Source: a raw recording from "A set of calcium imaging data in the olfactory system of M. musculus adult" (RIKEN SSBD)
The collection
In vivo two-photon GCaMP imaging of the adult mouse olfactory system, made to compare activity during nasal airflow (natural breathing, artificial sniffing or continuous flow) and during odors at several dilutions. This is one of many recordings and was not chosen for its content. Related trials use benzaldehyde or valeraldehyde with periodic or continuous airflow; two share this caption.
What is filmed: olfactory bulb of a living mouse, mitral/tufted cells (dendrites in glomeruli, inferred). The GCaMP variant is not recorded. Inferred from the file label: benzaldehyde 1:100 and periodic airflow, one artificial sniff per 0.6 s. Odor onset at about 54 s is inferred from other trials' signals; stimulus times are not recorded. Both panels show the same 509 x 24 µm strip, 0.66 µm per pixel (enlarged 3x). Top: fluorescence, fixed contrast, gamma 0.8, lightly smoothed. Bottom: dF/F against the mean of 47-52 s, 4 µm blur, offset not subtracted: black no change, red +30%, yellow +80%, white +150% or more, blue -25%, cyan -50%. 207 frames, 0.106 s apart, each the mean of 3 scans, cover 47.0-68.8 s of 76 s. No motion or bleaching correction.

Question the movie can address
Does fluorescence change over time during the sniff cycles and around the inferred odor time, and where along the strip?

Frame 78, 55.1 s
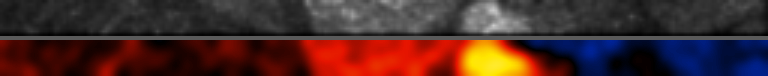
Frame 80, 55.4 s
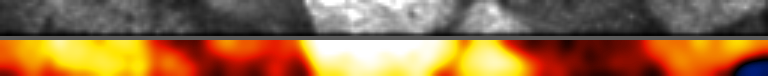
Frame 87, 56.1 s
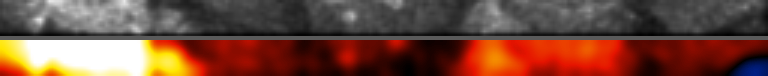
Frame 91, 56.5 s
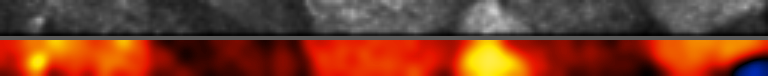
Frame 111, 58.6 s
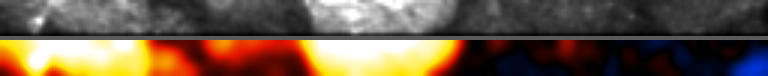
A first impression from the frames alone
Mid-strip tufts skip the second sniff and then respond unevenly, like irregular alternation that settles. Frames: a first burst above about 130-150% is followed by no burst near 56.1 s, with tufts at or slightly below average until 56.4 s. A burst near 135% then comes at 56.8 s, a small increment at 57.3 s, about 75% at 58.0 s, about 125% at 58.6 s and intermediate bursts later. The broad dim-half glomerulus fires on every one of these sniffs, so odor arrived. The notes report that the miss recurs in companion trials, including one with continuous airflow. Inference: a large volley leaves a local refractory state lasting about one sniff (transmitter depletion, presynaptic GABA-B inhibition, depolarization block of sensory neurons, or periglomerular inhibition). The glomerulus would then behave as a nonlinear oscillator driven near its recovery time, so the same odor sniff is represented differently from beat to beat.

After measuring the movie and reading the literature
One glomerulus predictably skips the second odor sniff
In all three benzaldehyde recordings examined, one odor-processing cluster in a mouse's brain fired hugely on the first sniff, stayed silent on the second while its neighbors responded, and then followed nearly the same uneven sniff-by-sniff sequence; why it does so was not tested.

The cause of this skip was not tested: no input-side imaging, drug, sniff-interval or concentration series, or airflow record comes with these movies. The event itself is clear. In 3 of 3 benzaldehyde trials and 0 of 3 valeraldehyde trials, the mid-strip glomerulus answers the first odor sniff and misses the second. In the main movie it reaches +274%, then falls through to -3% while the left glomerulus rises from 137 to 514% and two others respond; it returns at +267%. All 12 sub-regions skip together.

Could the processing make this? Each frame averages three scans (0.106 s), which would dilute a brief response but not remove one like its neighbors'. A response of a few percent hidden under indicator decay cannot be excluded, and in 144 the minimum is +8.5%, not zero. The excerpt covers the whole odor period. Clipping reaches 13% of pixels at peaks in 144, but cannot create a fall; motion is sub-micron in the main movie.

The later unevenness is not noise: ten-sniff sequences correlate at 0.95 to 0.98. Without the first three sniffs, Pearson r is 0.81 to 0.95 but rank correlation only 0.50 to 0.93. Continued alternation is not significant (p=0.27). So one skip, then a repeatable uneven sequence, not an alternating oscillator.

A second gap follows odor end in 2 of 2 periodic trials: the glomerulus is silent at a sniff that another registers, then answers later airflow (+99%, +72%), presumably residual odor. That fits a refractory period. Against burst size setting it, the equally large third burst is followed by a weaker response, not a skip, in 3 of 3 trials.

My leading inference, about 45%, is that highly sensitive receptor neurons stay depolarized past the second sniff. Repeat failure and sodium-channel inactivation are reported for receptor neurons, at about 5 Hz or in a mutant. The glomerulus leads its strongest neighbor by 0.13 to 0.17 s, but another starts earlier still without skipping, as does the left one with valeraldehyde. Local or presynaptic inhibition remains at 25%. Specificity to benzaldehyde is confounded: in valeraldehyde trials baseline is brighter, and in the periodic ones the glomerulus already follows airflow.

The nearest paper opened (PMC8059884) shows odor-dependent nonlinear glutamate input over successive inhalations. What is left as new is a silent second sniff with full return and a trial-stable sequence, in one glomerulus of probably one animal. The source paper could not be read and may already plot it.

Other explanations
Local bulbar inhibition or presynaptic GABA-B after the first volley, about 25%. For: it is local and could fit a gap after a large or long burst. Against: the equally large third burst gives no skip (0 of 3 trials); periodic valeraldehyde gives the same absolute increment in B (0.52-0.54 versus 0.51-0.55) with no skip, assuming equal display scaling and the same glomerulus; published GABA-B block in other glomeruli did not remove M/T suppression. Untested here.
Lateral inhibition from a neighbor active at the skip, about 8%. For: D (x 540-610) peaks at 70% in 146 and 74% in 147 while B is silent. Against: in 144 D is only 24-37% then, yet B still skips; A is active on other sniffs without silencing B. Glomeruli outside the strip are not seen.
Altered state, plane or odor strength rather than odor identity makes benzaldehyde and valeraldehyde trials differ: not excluded (see the confound under repeats); this limits 'odor-specific', not the skip itself.
Weaker delivery on sniff 2, under 5% as full cause. For: A's second peak is lower in 144 (414 versus 543) and slightly lower in 147 (541 versus 563) and 146 (514 versus 578). Against: A, C and E all still respond. No delivery record exists.
Random beat-to-beat variation, under 3%: sequence correlations 0.95-0.98.
Indicator saturation, focus or motion, under 2%.
Sustained alternation (oscillator locked at half the sniff rate): not shown. Lag-one correlation of the mean sequence is -0.76 over ten sniffs (permutation p=0.007), but -0.39 for sniffs 3-10 (p=0.27).

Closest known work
Nearest opened: PMC8059884 (passages opened), glutamate onto M/T dendrites with 2 Hz inhalation. Same: odor-dependent nonlinear changes over successive inhalations (facilitating, adapting, suppressive), seen already at glutamate input, with lower inhalation coherence at higher concentration depending on odor. Differs: the passages read do not describe one missing second sniff followed by full return, or a sniff sequence that repeats trial to trial. That sequence is what is left as new.
PMC8092659 (passages opened): says mouse receptor neurons respond unreliably or not at all to repeated stimulation around 5 Hz, citing Ghatpande and Reisert 2011, and that prolonged current inactivates sodium channels so restimulation gives no spikes. Same: failure after a first response. Differs: receptor neurons or a mutant, faster rate, no glomerular output sequence. The cited 2011 paper (PMC3098702) and the NCKX4 paper (PMC3245797) were not in the open collection.
PMC8578712 (passages opened): circuit and GABA-B block change adaptation over inhalations modestly; bears on the rivals.
PMC4672005 (passages opened): M/T responses change abruptly after the first sniff, resembling lower concentration. Differs: no skip and return in the passages read.
Lecoq et al. 2009 (PMC6666444, a check, not open; known here only as a citation): by title, peripheral adaptation codes for high concentration in glomeruli.

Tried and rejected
Sustained alternation: not significant after sniff 2. Sub-regions taking turns inside B: all 12 skip in 146. Lateral inhibition by D: weak in 144. Clipping, drift and repeated frames: excluded as causes. Skip set by burst size alone: the equally large third burst is not followed by a skip in 3 of 3 trials, nor are equal valeraldehyde increments, if display scaling is equal. Early onset as a predictor of skipping: fails for C in benzaldehyde and A in valeraldehyde. Unpredictable beat-to-beat representation: the sequence varies by sniff but repeats between trials.

